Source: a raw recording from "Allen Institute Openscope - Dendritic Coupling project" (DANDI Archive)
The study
Awake head-fixed mice, free to run on a wheel, watch Gabor-patch sequences and natural movies, whose learned patterns are violated in later sessions. Two depths of visual cortex are imaged at once to ask whether coupling between apical dendrites and cell bodies depends on how well visual input matches predictions.

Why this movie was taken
It is one of many recordings, not chosen for what it shows; this one has no violations. Female mouse 655042 (Cux2-CreERT2;Camk2a-tTA;Ai93, 94 days old), anteromedial visual area; two-photon GCaMP6f in layer 2/3 pyramidal neurons, brighter when calcium rises. Left: nominal depth 49 µm; right: 83 µm; both aimed at apical dendrites but may include upper somata. Contrast is set separately, and a bright cell can ghost at the same spot in the other panel. Blank screen 0 to 9.9 s, then 'rotate' Gabor sequences to 50.1 s (four 0.3 s images, 0.3 s blank, every 1.5 s). The mouse runs throughout (2.5 s means 10 to 54 cm/s, lowest near 0 and 22.5 to 27.5 s). Motion-corrected and denoised; 3 raw frames averaged per frame (about 0.31 s), so single images are barely separable. Scale not recorded; view may be rotated or mirrored.

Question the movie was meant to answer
Which structures at each depth change brightness, when, and does this relate to the Gabor sequences, running or the other plane?

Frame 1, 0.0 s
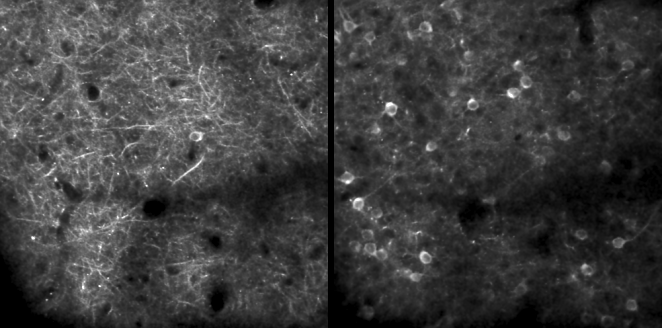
The shallow plane cuts through layer 1 of a higher visual area, where layer 2/3 pyramidal neurons spread their apical tufts: it holds a dense mesh of thin processes, some thicker dendrite segments and one ring-shaped soma. The deeper plane, though also aimed at dendrites, has reached the top of layer 2, since dozens of somata lie there as bright rings around dark nuclei, from which GCaMP6f is largely excluded. Blood vessels carry no indicator and appear as dark holes; one large vessel probably descends through both planes, and the broad dim band is probably the shadow of a vessel above.

In such neurons, somatic spikes admit calcium through voltage-gated channels and can propagate back into the dendrites, while tufts also receive feedback and neuromodulatory input and can generate local calcium events. The experiment asks how tightly these compartments couple when vision matches learned sequences.

For now the screen is blank and the mouse is running near its slowest, so any activity should be spontaneous or related to locomotion and arousal. Several somata and dendrites are brighter than their neighbours, but one frame cannot separate raised calcium from stronger expression or better focus. Nor does it show which tuft belongs to which soma.

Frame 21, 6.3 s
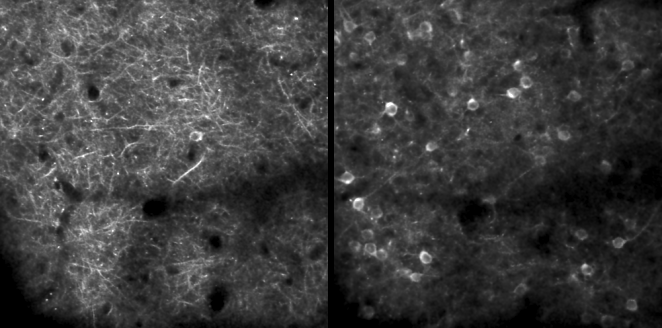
Two touching layer 2 neurons in the deeper plane probably fire bursts in quick succession. The first soma rises at 1.3 s, is brightest from 1.6 to 2.2 s and has mostly faded by 4.1 s; its neighbour lags by about half a second, peaks at 2.2 to 2.8 s and fades by about 5 s. A quick rise and a decay over about a second fit spike-driven calcium entry followed by extrusion and buffering, as GCaMP6f reports it. With the screen blank, no Gabor can have driven this; shared local input or arousal is possible.

The first burst has a partner in layer 1: short dendrite stretches around the position above that soma, one curving along a small vessel, flare at 1.3 to 1.9 s and are nearly dark by 2.5 s, so a soma and its tuft probably fired together. One patch directly above it may be a ghost. A separate, star-shaped arbor in one corner of the shallow plane behaves more independently: it brightens from 2.2 s, peaks near 4.7 s, when both somata have faded, and settles by 6.3 s. A dendrite cluster that was bright at the start has dimmed, so it was probably active then.

Most bright rings, including the shallow soma, stay constant, so their brightness mostly reflects expression or resting calcium. No field-wide rise accompanies the running.

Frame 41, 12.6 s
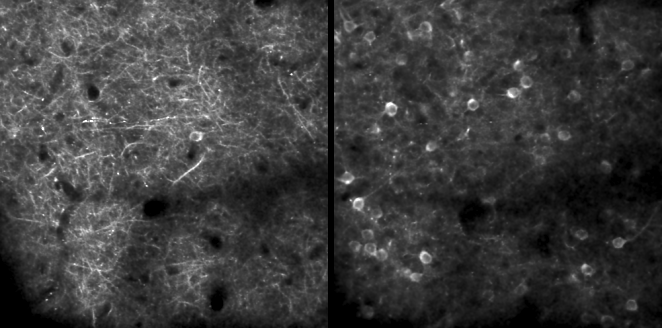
A branched layer 1 tuft probably fires soon after the Gabor sequences begin at 9.9 s. At 10.4 to 10.7 s a crossbar, a straight segment near the edge and a compact stretch near a small vessel rise together, by roughly 70 to 120%, and have lost most of it by 11.3 s. A thick oblique process in the deeper plane rises by about 90% in step. Such synchrony suggests one arbor cut at two depths, though neurons sharing input could look alike. The event falls within the first sequence, so a visual response is possible, but the second sequence evokes nothing as strong.

During the blank screen, a process near the edge of the shallow plane flares at 7.3 s and, more weakly, at 9.5 s, a spontaneous or running-related event with no obvious partner among the deeper somata.

Another process is slower. A short row of puncta brightens gradually from about 8.5 s, and by 11.7 to 12.6 s a long, thin, beaded line beside it also glows. Its straight, beaded course suggests an axon with calcium rising in its boutons, though a spiny dendrite is possible. Because the rise starts before the first Gabor, the stimulus cannot have started it, but might have strengthened it. Faint spots at the same place in the deeper plane are probably its ghost.

Most layer 2 somata stay steady, so sequence onset recruits no obvious population response here.

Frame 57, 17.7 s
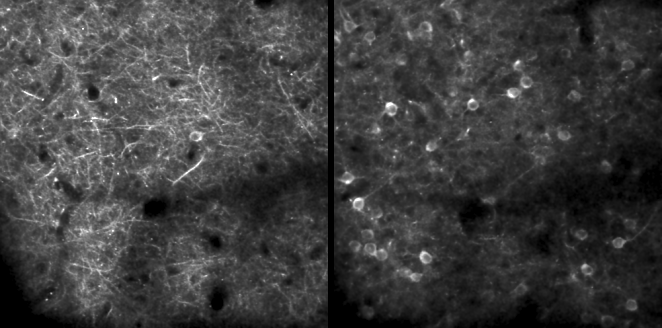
The branched layer 1 tuft that fired at 10.7 s fires again at the end of this interval. Between 17.3 and 17.7 s the straight segment near the edge, the compact stretch near a small vessel and the crossbar beside the row of puncta brighten together, and the thick oblique process in the deeper plane rises by about 140% with them. Repeating the same set of pieces favours one arbor cut at two depths, as a back-propagating spike or tuft-wide event would fill its branches together. The corner arbor active at 4 to 5 s also begins to brighten, so other neurons may share input. A sequence began at about 17.4 s, which barely leaves time for a visual cause, and most earlier sequences evoked no such flare, so this is not a reliable response.

Before that, the edge process that flared at 7.3 s flares again at 12.9 s. The long beaded process peaks near 13.2 s and dims by about 15 to 16 s, while its neighbouring puncta fade more slowly, so its calcium rise outlasted a single brief GCaMP6f transient and probably reflects repeated firing. A tiny spot beside the large vessel peaks at 14.2 s and is mostly gone by 15.1 s.

No layer 2 soma flares clearly alongside the tuft. Its soma may lie outside the deeper plane, or the tuft activity may be local.

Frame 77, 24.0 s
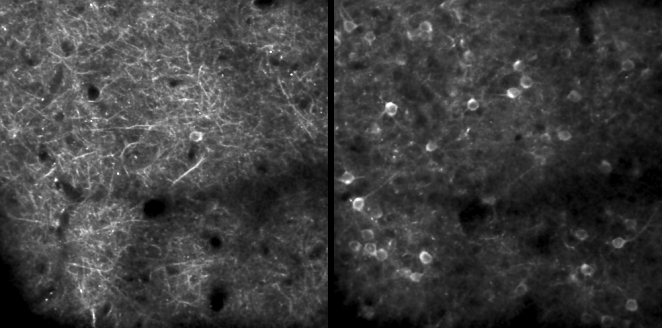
The tuft that fired at 17.7 s clears quickly: its pieces lose most of their calcium by 18.0 to 18.3 s, nearly together, as one arbor would. A weaker second rise follows near 19.2 s, clearest in its deeper oblique process, soon after the sequence begun near 18.9 s; later sequences do not reignite it.

Another arbor then fires. At 20.2 to 20.8 s the thick dendrite beside the large vessel brightens by about 30%, and a branch point at the vessel wall in the deeper plane brightens in step by roughly 80%, so the two are probably parts of one neuron. The rise is already clear in the frame at 20.2 s, so the sequence due near 20.4 s is unlikely to have started it.

At 23.0 and 23.6 s the edge process that flared at 7.3 and 12.9 s fires again, together with puncta along its course, and it is still bright at 24.0 s. A few small spots in a distant corner also brighten by 23.0 s, perhaps spines or boutons. The mouse has slowed, but one coincidence is weak evidence for a link to running.

No layer 2 soma flares with any of these events.

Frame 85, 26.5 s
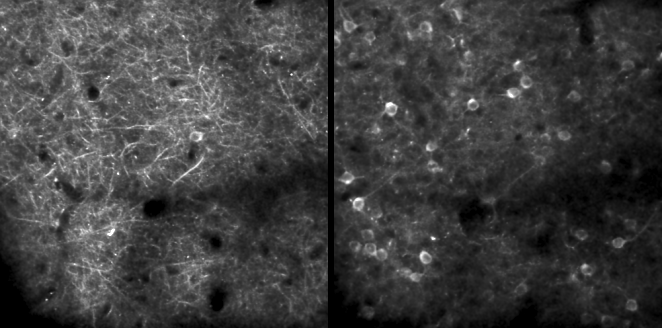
Calcium now rises in a short, two-lobed piece of neurite in the layer 1 mesh: it is at rest at 25.2 s, clear at 25.5 s, doubled in brightness at 25.8 to 26.2 s and still high at 26.5 s. A rise over about 0.6 s followed by a plateau suggests repeated spikes or sustained local entry, in a dendrite crossing the plane or a large bouton. A spot in the deeper plane follows the same time course, but is offset, so it is not a simple ghost. It is probably an oblique continuation of the same neurite, though a co-active neighbour is possible. The process active at the edge at 24.0 s has faded by 24.9 s.

At 26.5 s, scattered thin processes in layer 1, including some near the shallow soma, brighten together with a soma-like cluster and a few other spots in the deeper plane. That may be the start of a shared event across planes. A sequence began at about 26.4 s, but so little delay makes a visual cause uncertain, and a small focus shift could contribute.

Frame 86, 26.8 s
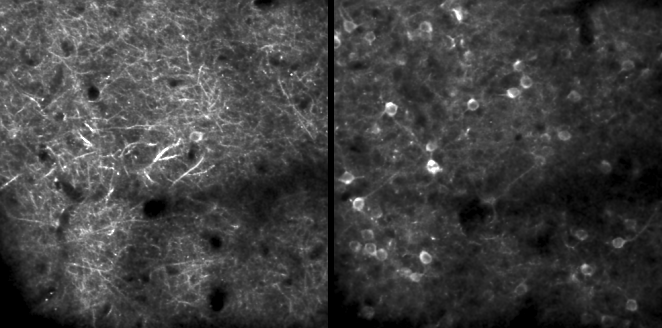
A shared event now spans both depths, and it looks like a burst of somatic spikes filling an apical tuft with calcium. In layer 2, the soma-like cluster that was rising at 26.5 s becomes one of the brightest cells in its plane, and a thin process running toward it lights up. In layer 1, a thick forked dendrite near the shallow soma and many separate stretches flare in the same 0.3 s, spread around the position above that cell. Back-propagating spikes would fill branches together like this, so it is the best candidate so far for soma-tuft coupling, though the frames cannot trace the connection or show which compartment led. A second layer 2 cell flares too, so several neurons may share input.

Most other somata, including the shallow one, stay constant, so a focus shift now looks unlikely. The sequence begun at 26.4 s may contribute, but earlier ones produced nothing comparable. The two-lobed neurite is already fading, apparently on its own timing.

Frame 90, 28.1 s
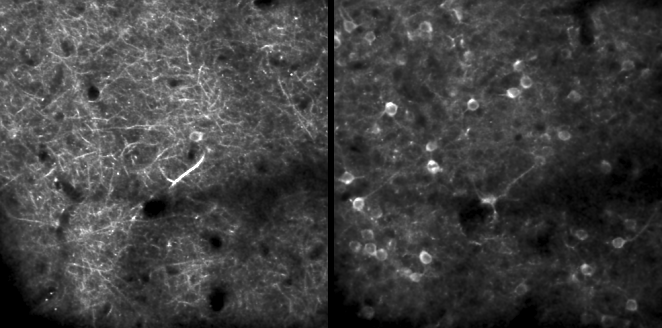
The first tuft event ends and a different neuron's dendrite becomes active, so these two overlapping arbors act independently. The forked dendrite and scattered layer 1 stretches lose calcium steadily from 27.1 s. The layer 2 soma stays bright until about 27.7 s and has dropped by 28.1 s. This broadly shared decay fits one neuron's tuft and soma clearing a common spike burst, though several neurons could still contribute.

At 28.1 s, a neighbouring thick dendrite beside the large vessel flares abruptly, together with a short side branch and spots around the vessel. It had stayed moderately bright while the fork faded. In the deeper plane, a branch point at the vessel wall and an oblique process brighten in the same frame. They may be the lower part of the same arbor, but their course runs close enough that some ghosting is possible. No soma clearly flares with it, so back-propagating spikes and a local dendritic event both remain possible. A sequence began near 27.9 s, but the preceding one coincided with a different arbor's activity.

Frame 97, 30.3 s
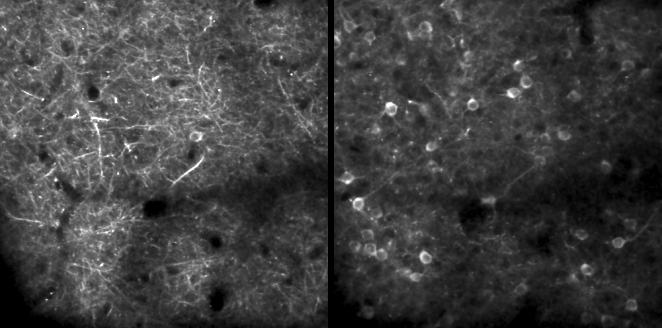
The dendrite beside the large vessel fires calcium twice. Its thick layer 1 segment stays high to 28.4 s, falls by 28.7 to 29.0 s, recovers by 29.6 s and is dropping again at 30.3 s, and the branch point at the vessel wall in the deeper plane follows each step, as it did at 20.5 s. Such repeated co-variation supports one arbor cut at two depths, though ghosting may add to it. The two rises come shortly after the sequences at about 27.9 and 29.4 s, so a visual response is plausible, but two repeats could be chance.

The branched tuft with the crossbar, active at 10.7 and 17.7 s, now fires a third time. Its long branch and crossbar rise from 29.6 s and are brightest at 30.3 s, with the same segment and spot as before. The thick oblique process in the deeper plane rises with them each time, so it is probably a continuation of this arbor. It ends in a hazy patch about as wide as a soma, which might be the top of the parent cell just below the plane. No sharply focused soma flares; the lobed layer 2 neuron, which lies nearly beneath the branch, is fading throughout, so it is an unlikely driver of this tuft.

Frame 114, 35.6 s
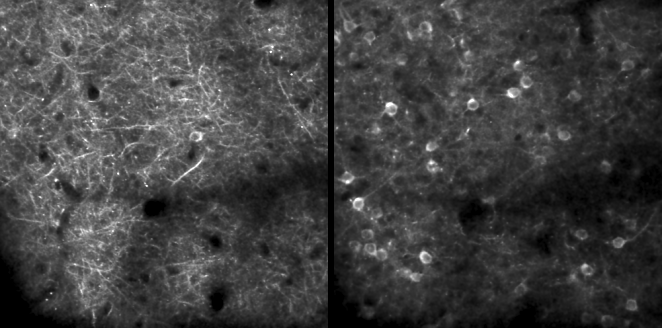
Layer 1 returns to rest after the last tuft event, then the lobed layer 2 neuron that fired at 26.8 s fires again, more weakly. The long branch and crossbar that filled at 30.3 s lose most of their calcium by 30.6 s and blend into the mesh by about 32.2 s. Their neighbours and the oblique process in the deeper plane fade too, as expected if one arbor cleared a shared calcium load.

The dendrite beside the large vessel returns to its bright resting level and shows no clear rises with the sequences at about 30.9, 32.4 and 33.9 s, weakening the visual reading of its earlier double event.

The lobed soma, faint at 34.7 s, rises at 35.3 s and peaks at 35.6 s at about a third of its earlier rise. In the same frames the forked layer 1 dendrite and the scattered stretches of its presumed tuft brighten, by about 30 to 60%. A weaker somatic event with a weaker tuft event is what graded invasion of the tuft by spikes would give, and strengthens their pairing. The long branch above this cell stays at rest, so it belongs to another neuron. A sequence began near 35.4 s, hardly early enough to start this rise.

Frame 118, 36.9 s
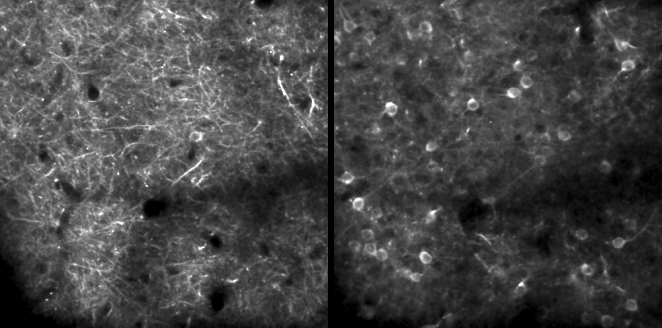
Several neurons now raise calcium almost together, at least one probably in both its soma and tuft. The lobed neuron active at 35.6 s has faded to near rest before the wider event. By 36.6 s a long layer 1 dendrite near the edge and a neighbouring forked branch beside a small vessel brighten, and both are stronger at 36.9 s. The layer 2 soma almost beneath them brightens in step, and so, by 36.9 s, does a large pyramidal cell beside it. Back-propagating spikes could link these somata to the branches above, but neither the connection nor which compartment led can be resolved.

Distant deeper-plane cells and dendrites and several short layer 1 stretches flare too, and the diffuse signal between cells rises by roughly a tenth in both planes. That is too widespread for one arbor and points to shared input or a state change; the mouse is slowing from about 43 to 22 cm/s. Most bright somata stay steady, which argues against a focus shift. The rise comes about 1.2 s into the sequence begun near 35.4 s and before the one due near 36.9 s; a late response remains possible, though earlier sequences were followed by nothing comparable.

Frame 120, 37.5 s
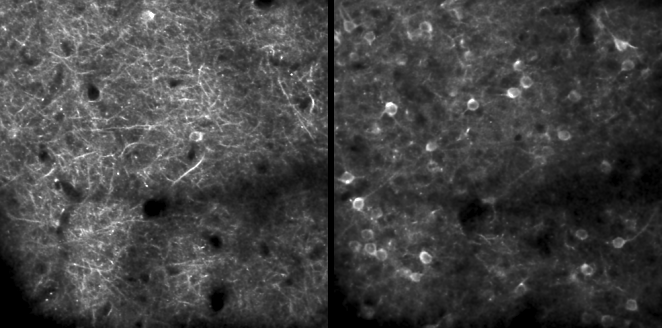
The wider event ends quickly while two neurons keep their calcium high, so the cells are not locked together. The long layer 1 dendrite loses most of its excess by 37.2 to 37.5 s, and the layer 2 soma almost beneath it dims over the same frames. Rising and falling together strengthens the case for one neuron's soma and tuft sharing a spike burst, although shared input remains possible. The scattered dendrites in the deeper plane and the short stretches beside the thick layer 1 dendrite also subside by 37.5 s.

Just beside the fading soma, the large layer 2 pyramidal cell that rose at 36.9 s holds its calcium at about three times rest through 37.5 s, in its soma and the dendrites spreading from it, probably during continued firing. The forked layer 1 branch beside the small vessel, after a partial fall, holds a similar plateau, so it probably belongs to this cell and not to the fading one. A compact, soma-like body in the shallow plane also rises by 37.2 s and stays high, with no match in the deeper plane. A sequence was due near 36.9 s, so a visual contribution is possible but unproven.

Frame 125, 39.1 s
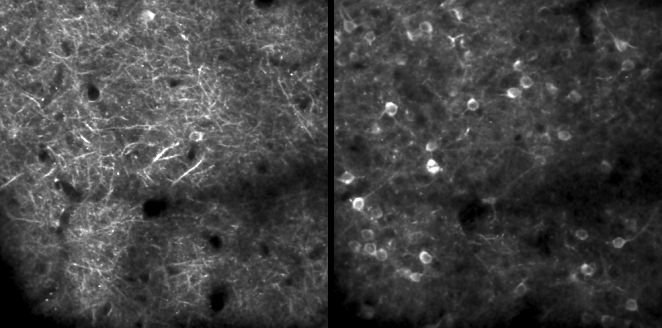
The lobed neuron fires a third time, and its presumed tuft fills with it, the strongest sign of soma-tuft coupling so far. The soma shows a small rise from 37.8 to 38.5 s, is much brighter at 38.8 s and brighter still at 39.1 s. The forked layer 1 dendrite near the shallow soma and the scattered stretches around the position above this cell follow both steps. After 26.8 and 35.6 s, this third match strongly favours one neuron, although its branches cannot be traced nor the leading compartment told. All three main rises began close to a sequence onset (about 26.4, 35.4 and 38.4 s), but the small rise did not, and most sequences between them evoked nothing similar.

The large pyramidal cell and the layer 1 fork beside the small vessel stay bright until about 38.5 s and fade together, so the fork probably belongs to that cell. One of the two neurons that flared together at the start fires at 38.1 to 38.5 s without its neighbour, so that pair is not locked. The dendrite beside the large vessel peaks briefly at 37.8 s, before the new sequence, which argues against a fixed stimulus delay.

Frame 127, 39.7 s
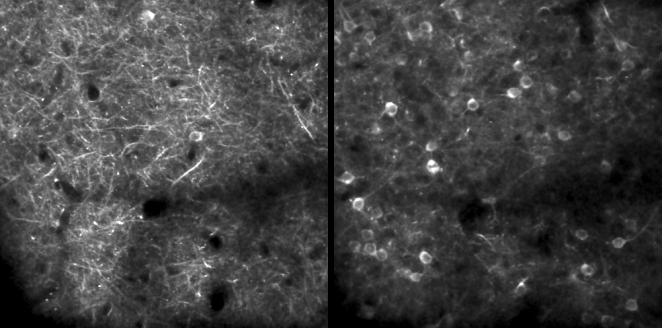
The repeated soma-tuft event is ending, with the tuft leading the decline. The forked layer 1 dendrite and its scattered companions have lost about half of their calcium excess by 39.7 s, while the lobed layer 2 soma has lost only about a quarter. In layer 5 neurons of visual cortex, calcium signals also rise and decay more slowly in somata than in dendrites (PMC6974354), so this lag fits one spiking neuron; the dendrites' larger surface for their volume would help them clear calcium, though continued somatic firing could also produce it. The dendrite beside the large vessel is near rest, again independent of the fork.

Other arbors take over. A long layer 1 dendrite near the edge, along the line of the one active at 36.9 s, brightens at 39.7 s. A deeper process near the large pyramidal cell brightens too, but that cell's soma dims, so it is an unlikely driver. Elsewhere, a small layer 2 cell flares as layer 1 stretches roughly above it brighten; both also flared at 36.9 s, which makes them a repeated soma-tuft candidate. Both times the rise came about 1.0 to 1.3 s into a sequence, so a response to its late images is possible, though the sequence between them evoked none.

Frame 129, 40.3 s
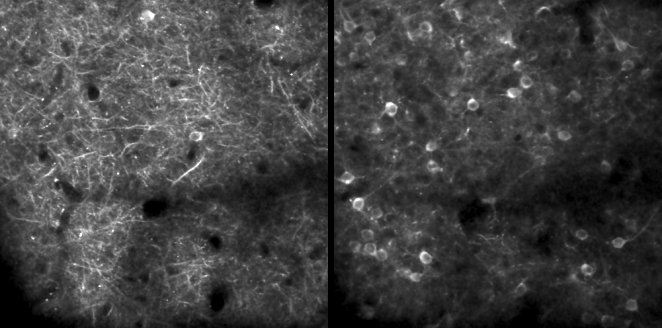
The lobed layer 2 neuron finishes its event. Its soma, still at about three quarters of its peak excess at 39.7 s when the layer 1 tuft was near half, drops sharply by 40.0 s and to about a quarter at 40.3 s, with most tuft pieces a step lower throughout. That fits slower calcium clearance in a soma than in thin dendrites, without needing prolonged firing.

The small layer 2 cell that flared at 39.7 s fades together with the layer 1 stretches above it: at 40.0 s the soma keeps about 60% of its excess and the stretches 40 to 70%, and all are low by 40.3 s. This supports the pairing but shows no clear lag between compartments. The long layer 1 dendrite near the edge stays bright to 40.0 s and has dropped by 40.3 s.

At 40.0 s a bright, irregular cell or dendrite cluster and a distant curved soma edge flare in layer 2, along with spots and a short segment in layer 1 that weaken by 40.3 s. A sequence was due near 39.9 s, leaving barely time for a visual response. The dendrite beside the large vessel stays close to its resting level.

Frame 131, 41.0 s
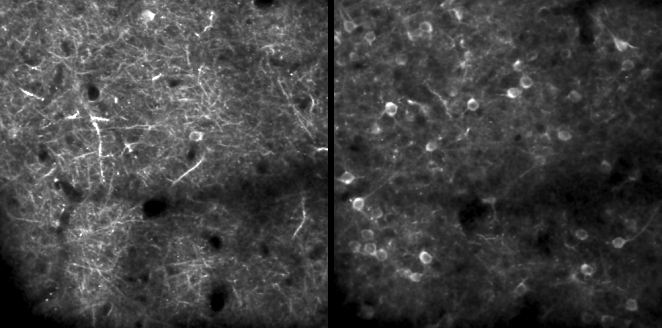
A single large tuft in layer 1 fills with calcium, the same arbor that fired at 10.7, 17.7 and 30.3 s. Its crossbar is near rest at 40.3 s. By 40.7 s the crossbar and long branch are clearly brighter, and at 41.0 s they are about double their resting brightness or more, with side branches and several short stretches rising around them. This stepwise build-up over two frames suggests repeated spikes or a regenerative tuft event rather than one spike.

In the deeper plane, the oblique processes near this tuft also brighten, as in all three earlier events, so they are probably its continuations. The hazy patch at the end of the thicker one brightens too, but no sharply focused soma flares, and the lobed layer 2 cell almost beneath the branch fades as it rises, so it is not the driver.

Distant layer 1 dendrites and the large pyramidal cell brighten too, so input may be shared. The rise comes about 0.8 to 1.1 s into the sequence begun near 39.9 s. The events at 10.7 and 30.3 s also peaked late in a sequence, but the one at 17.7 s came within 0.3 s of an onset and most sequences evoked none, so the link remains uncertain.

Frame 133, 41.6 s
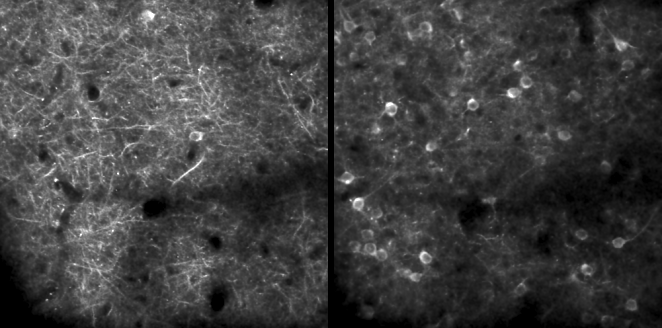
The large layer 1 tuft clears its calcium within about 0.6 s, so this was a brief burst or regenerative event with no sustained firing after its peak. Its long branch and crossbar dim by about a third at 41.3 s; by 41.6 s the branch has sunk into the mesh and only part of the crossbar remains faintly raised. The short stretches around them fall in step, as pieces of one arbor would, though neurons sharing input could look alike. The fall is no faster than after 30.3 s, when most of the excess went within one 0.3 s frame.

The oblique processes in the deeper plane fade over the same frames, another matching rise and fall that strengthens their case as continuations of this tuft. Still no sharply focused soma follows it, so its source stays unknown. The large pyramidal cell is brightest at 41.3 s, when the tuft is already falling, and so is probably a separate neuron.

The distant layer 1 dendrites also settle, while the one beside the large vessel is near rest. A sequence began near 41.4 s, with no new flare yet.

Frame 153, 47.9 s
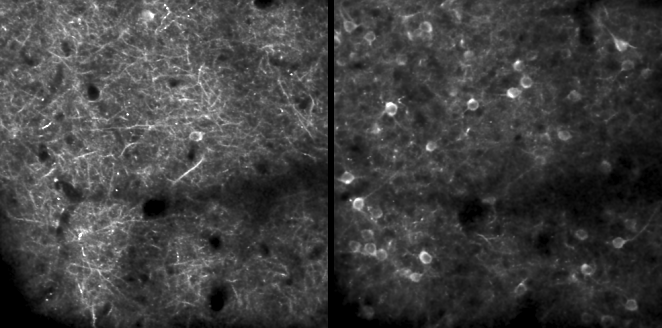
Slow, axon-like activity now dominates layer 1, punctuated by brief events in separate cells. A beaded, forked process beside the compact shallow soma is inconspicuous at 42.6 s, lights up by 43.8 s and still glows at 47.9 s. Its string of puncta suggests boutons of a local or incoming pyramidal axon, though spines are possible; a rise lasting about 4 s, across several sequences, needs repeated firing. The edge process that has flared since 7.3 s fires in two bouts, at 43.2 to 44.1 s and 46.7 to 47.6 s, falling almost to rest between them.

The small layer 2 cell that flared at 36.9 and 39.7 s flares again at 45.7 and 47.3 s, and a layer 1 stretch roughly above it follows, so this soma-tuft pairing is now well repeated. These rises come about 1.0 to 1.4 s after a sequence onset, as before, which suggests a response to the last image or the blank after it, although several sequences evoke little. The large pyramidal cell peaks at 44.1, 46.0 and 47.3 s and the layer 1 fork beside the small vessel follows each peak, strong support for one neuron; these peaks also fall near the end of a sequence.

A compact layer 1 cluster flares separately at 47.0 s.

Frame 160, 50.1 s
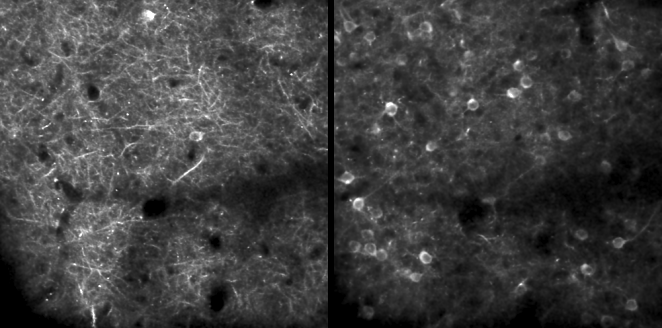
The recording ends with local, mostly unsynchronised calcium activity. The compact shallow soma brightens steadily from 48.5 s to 50.1 s, while the beaded process beside it fades from about 49 s and is inconspicuous at the end. These opposite courses suggest that the process is not simply filled by that cell, and probably belongs to another neuron.

The small layer 2 cell flares again at 48.9 s and is rising once more at 50.1 s. Each rise again comes near the end of a sequence, so this cell, silent before 36 s, is the best candidate here for a stimulus-timed response. The compact layer 1 cluster seen at 47.0 s flares again at 48.5 s and fades by 49.2 to 49.5 s, as expected after a brief spike burst or local calcium event. The edge process fires again at 49.8 to 50.1 s. The large pyramidal cell and the fork beside the small vessel dim further, more support for their pairing, while a process near that cell lights up at 50.1 s.

The dendrite beside the large vessel rests and most layer 2 somata hold steady. The last sequence, begun near 48.9 s, evokes no common response, so there is no general onset locking, and running cannot be separated from arousal.

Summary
Layer 2 pyramidal neurons fire spikes that admit calcium at the soma and can invade their apical tufts in layer 1, where tufts also receive feedback and can generate local calcium events. Here, activity was sparse and mostly brief: most somata, many visible only by resting or expression-level GCaMP6f, hardly changed. During the blank screen, two layer 2 cells fired half a second apart, the first with layer 1 dendrites around it. One branched tuft fired at 10.7, 17.7, 30.3 and 41.0 s with an oblique process in the deeper plane but no sharply focused soma. A lobed layer 2 soma brightened with a forked dendrite and scattered layer 1 stretches at 26.8, 35.6 and 39.1 s, probably one neuron's soma and tuft. The dendrite beside the large vessel fired at 20.5, 28.4, 29.6 and 37.8 s. Many neurons rose together at 36.6 to 36.9 s; afterwards a large pyramidal cell, a small layer 2 cell and slow, axon-like signals stayed active to the end.

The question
The movie answers this partly. It shows well which structures changed: dendrites, tufts and puncta in layer 1, and a few somata and oblique processes in the deeper plane. Coupling between planes is best supported for the lobed soma and its fork, large in both at 26.8 and 39.1 s and small in both at 35.6 s. The crossbar tuft and deeper process, the large pyramidal cell and the fork beside the small vessel, and the small cell and stretches above it also repeat together; ghosting limits only pairs in register. No general onset response appears: the whole-field signal does not follow sequence onset. From 36.6 s, however, the small cell, and less strictly the large pyramidal cell, rose mainly about 1.0 to 1.5 s into sequences, though not in every one. Sub-second order is barely resolved. Activity was denser in the slower running periods (start, 22.5 to 27.5 s, 35 to 40 s), but three such spells, with stimuli in two, cannot separate running from arousal or chance.

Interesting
First, the crossbar tuft filled four times without a sharply focused flaring soma. It could be a local dendritic event, but in layer 5 of visual cortex only about 1.4% of tuft events lacked a somatic partner (PMC6974354), and here its deeper process ends in a hazy, soma-wide patch, so its soma may lie below the plane. I am sure of the repeat, unsure of the cause. Tracing the arbor in a volume stack, then imaging its soma and tuft together, would decide.

Second, the small layer 2 cell, silent before 36 s, then flared near the end of several sequences, with layer 1 stretches in step. It may answer the last image or the blank after it, gated by a change in state; confidence is moderate, since it was picked out from many structures over about ten sequences. Following it through the rest of the block, with sequence order varied, would test this.

Third, the lobed neuron's tuft dimmed before its soma (39.4 to 40.3 s, and similarly after 26.8 s). Faster clearance in thin dendrites is likely, but continued somatic firing is possible; confidence is moderate. Faster imaging with simultaneous somatic recording would separate them. Slow beaded processes (about 8.5 to 16 s and 43.8 to 47.9 s) may be repeatedly firing axons; reconstruction would test their identity.

